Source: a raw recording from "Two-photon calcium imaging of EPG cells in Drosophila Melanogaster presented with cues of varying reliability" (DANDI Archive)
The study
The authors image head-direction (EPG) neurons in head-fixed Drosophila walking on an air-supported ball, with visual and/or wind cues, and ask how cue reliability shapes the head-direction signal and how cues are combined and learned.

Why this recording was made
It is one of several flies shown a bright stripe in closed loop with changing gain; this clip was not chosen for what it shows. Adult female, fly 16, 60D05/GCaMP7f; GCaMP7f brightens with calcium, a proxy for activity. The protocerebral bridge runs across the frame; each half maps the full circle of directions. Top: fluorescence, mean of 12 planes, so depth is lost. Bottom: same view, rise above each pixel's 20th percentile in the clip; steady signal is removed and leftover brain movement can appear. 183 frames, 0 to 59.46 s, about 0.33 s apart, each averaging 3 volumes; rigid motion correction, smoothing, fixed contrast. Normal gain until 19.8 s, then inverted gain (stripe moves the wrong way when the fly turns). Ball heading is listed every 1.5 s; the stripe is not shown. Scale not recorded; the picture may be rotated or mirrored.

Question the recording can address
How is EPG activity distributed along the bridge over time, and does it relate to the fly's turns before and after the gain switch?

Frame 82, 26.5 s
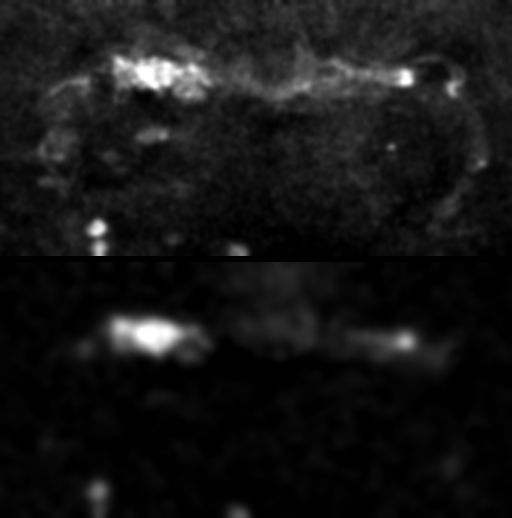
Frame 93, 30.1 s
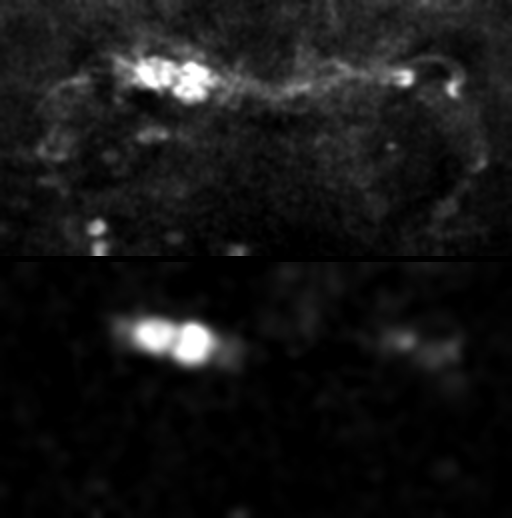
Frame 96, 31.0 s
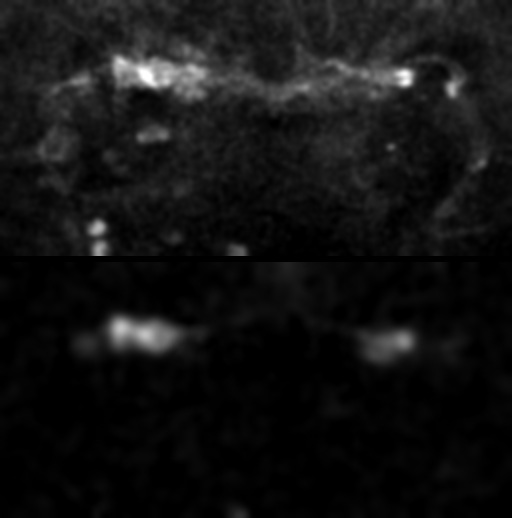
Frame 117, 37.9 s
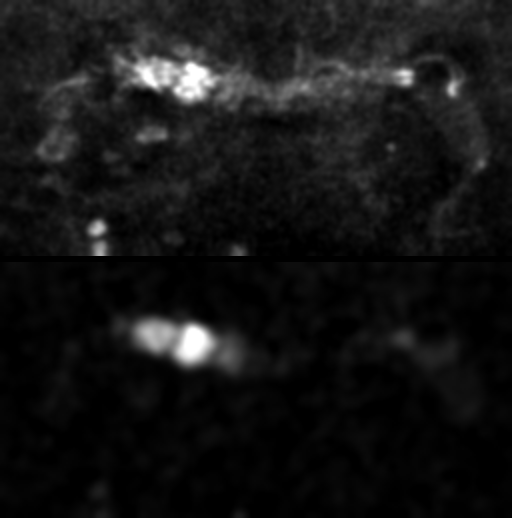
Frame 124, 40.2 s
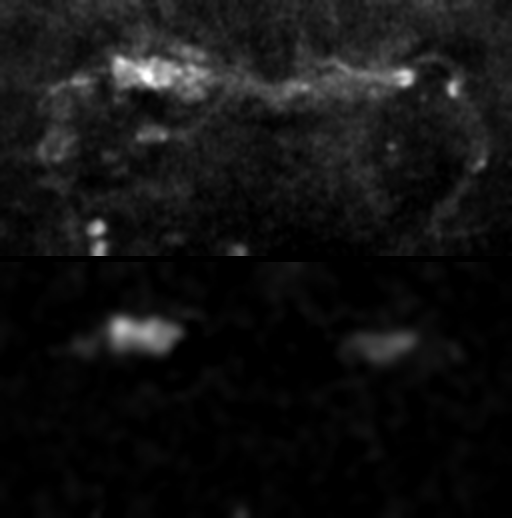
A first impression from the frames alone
The bump goes the body's way first, collapses, then reappears where the inverted stripe should be. Seen: during the turn (33.0-34.5 s) activity slides toward the brighter half's lateral tip and medially in the other half. It fades by about 36.6 s and is intense again at 37.9 s, about 90° further forward, while heading is nearly constant. Known: PEN input shifts the bump with turns and ring neurons anchor it to landmarks. Inference: under conflict the compass may be updated in two stages, first by self-motion and then by a visual reset that passes through low activity instead of sliding along the ring. A slide, a lag and a collapse-and-reset are different mechanisms, and this sequence looks like the third.

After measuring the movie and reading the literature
Compass bump fades between turns, returns shifted
After one large turn in a reversed visual world, a fly's compass activity moved with the body, faded while heading stayed still and came back about 70 degrees away at about the time the fly turned back; only 1 of 29 large turns in six flies showed this sequence, so a separate visual reset is possible but not established.

What cannot be tested comes first. A visual reset needs full-rate heading and stripe position; the clip gives heading every 1.5 s and no stripe. A repeat test could be run and went against a general rule: 1 of 29 large inverted-gain turns, in 1 of 6 flies, shows the whole sequence.

Compass (EPG) neurons hold a bump of activity that turning signals push and landmarks anchor. Inverting the stripe sets these inputs against each other. In normal gain the bump followed heading with a clear sign (r = -0.90), fixing the self-motion direction. Around the +84 degree turn it moved from 231 to 163 degrees, the self-motion way, though part of the move had begun by 33.0-33.3 s. It stayed near 175 degrees for about 3 s, about 92 degrees from the inferred stripe position; no other of 67 bright frames was more than 80 degrees off. Meanwhile peak signal fell to 0.36 of the median. It returned at 37.6-37.9 s about 70 degrees away.

The claim that heading was constant fails: it falls from 102 to 34 degrees between 37.5 and 39.0 s. That turn predicts a +68 degree self-motion shift. The stripe predicts nearly the same landing place if heading was still 84-102 degrees, but misses by about 55 degrees if the turn was over. The accounts cannot be separated. Jump and fast slide cannot be separated either.

Dimming has a simpler candidate. In this fly's inverted part, signal rises with turning speed (rho 0.52, detrended 0.60, 25 intervals), as known for EPG neurons. Against this, the relation vanishes over the whole clip after detrending, and low-turn periods at 3-6 s and 24.0-25.5 s were bright. Whether the fly stood still is untested; a jitter proxy for walking failed.

Parts of the sequence recur. Six of 29 turns begin with a self-motion shift of at least 20 degrees, and three of these later move the stripe's way, two of them without dimming. Deep troughs also follow turns in f18 and f27.

Averaging 12 planes could hide depth movement, although background stayed stable; averaging three volumes blurs the transition; and a 60 s excerpt gives few turns.

The source paper reports cue following and early unpredictability, and excludes immobile moments. The nearest result is in mice: fast cue-driven resets accompany reduced network gain, as continuous rotations. What remains new is one ambiguous fly event.

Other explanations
1. Visual reset after a self-motion error (about 28%). FOR: mismatch of about 92 deg for about 3 s, unlike 67 of 67 other bright frames; landing is within -14 to +6 deg of the stripe fit if heading was still 84-102; the troughs at 44.1-45.4 and 49.0-52.6 s, with little prior mismatch, are followed by smaller shifts, about 30 and 40 deg. AGAINST: the landing is 54-56 deg off if heading had already reached 34; the stripe did not move the bump for about 3 s; the return turn fits equally; 1 of 29 turns. The stripe is inferred, not shown.
2. Bump follows the stripe throughout, with lag and turns hidden between samples (about 10%). FOR: best inverted-part lag 1.0 s, r = +0.58. AGAINST: three heading samples (98, 105, 102) beside a bump about 92 deg off.
3. Depth movement or bleaching (about 5%). FOR: planes averaged; brightness declines over the clip; a bright tract dims by about a fifth and stays dim. AGAINST: bump recovers within 0.6 s, background stable.

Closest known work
Nearest: PMC10060160 (opened), mouse thalamic head-direction cells after a cue shift; fast resets come with a substantial fall in network gain. Same: low activity around reorientation to a cue. Different: mouse; resets are continuous rotations through all intermediate angles; many events.
PMC5440168 (opened): P-EN turn signals update E-PG; bump amplitude varies with angular velocity. Same: self-motion shift, weaker bump at low turning. Different: no gain inversion in the passages read.
PMC9729112 (opened): EPG amplitude rises with rotational speed. Same: dimming when not turning. Different: concerns dopamine and plasticity.
PMC12321575 (source, opened): same experiment; cue following and early unpredictability, not this sequence.
Left as new: one fly event in which a roughly 92 deg mismatch, dimming and re-formation coincide; its cause is untested.

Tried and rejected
Three-part test over 29 large inverted-gain turns: 1 passes. Image jitter as a walking proxy: tracks turning in only 1 of 6 movies (f17, rho 0.37, p 0.02; main rho 0.15, p 0.35), so it cannot time the return turn. Lag scan in six movies for a clock misalignment: no common shift; f24 peaks at negative lag in normal gain. Frame 116 as a mixture of 115 and 117: coefficients 0.61 and 0.41, R2 0.67, residuals up to 0.13 with noise SD 0.076; cannot separate a jump from a fast slide. Phase steps at 51-52 s rejected because the bump is too weak (amplitude ratio 0.03-0.05). My first version said no other fly dimmed as deeply: true against each clip's median (lowest 0.45, f17), but against the pre-turn peak f27 falls to 0.40-0.41 and f18 to 0.45-0.48. Not possible here: full-rate ball and stripe records, single planes, PEN silencing.

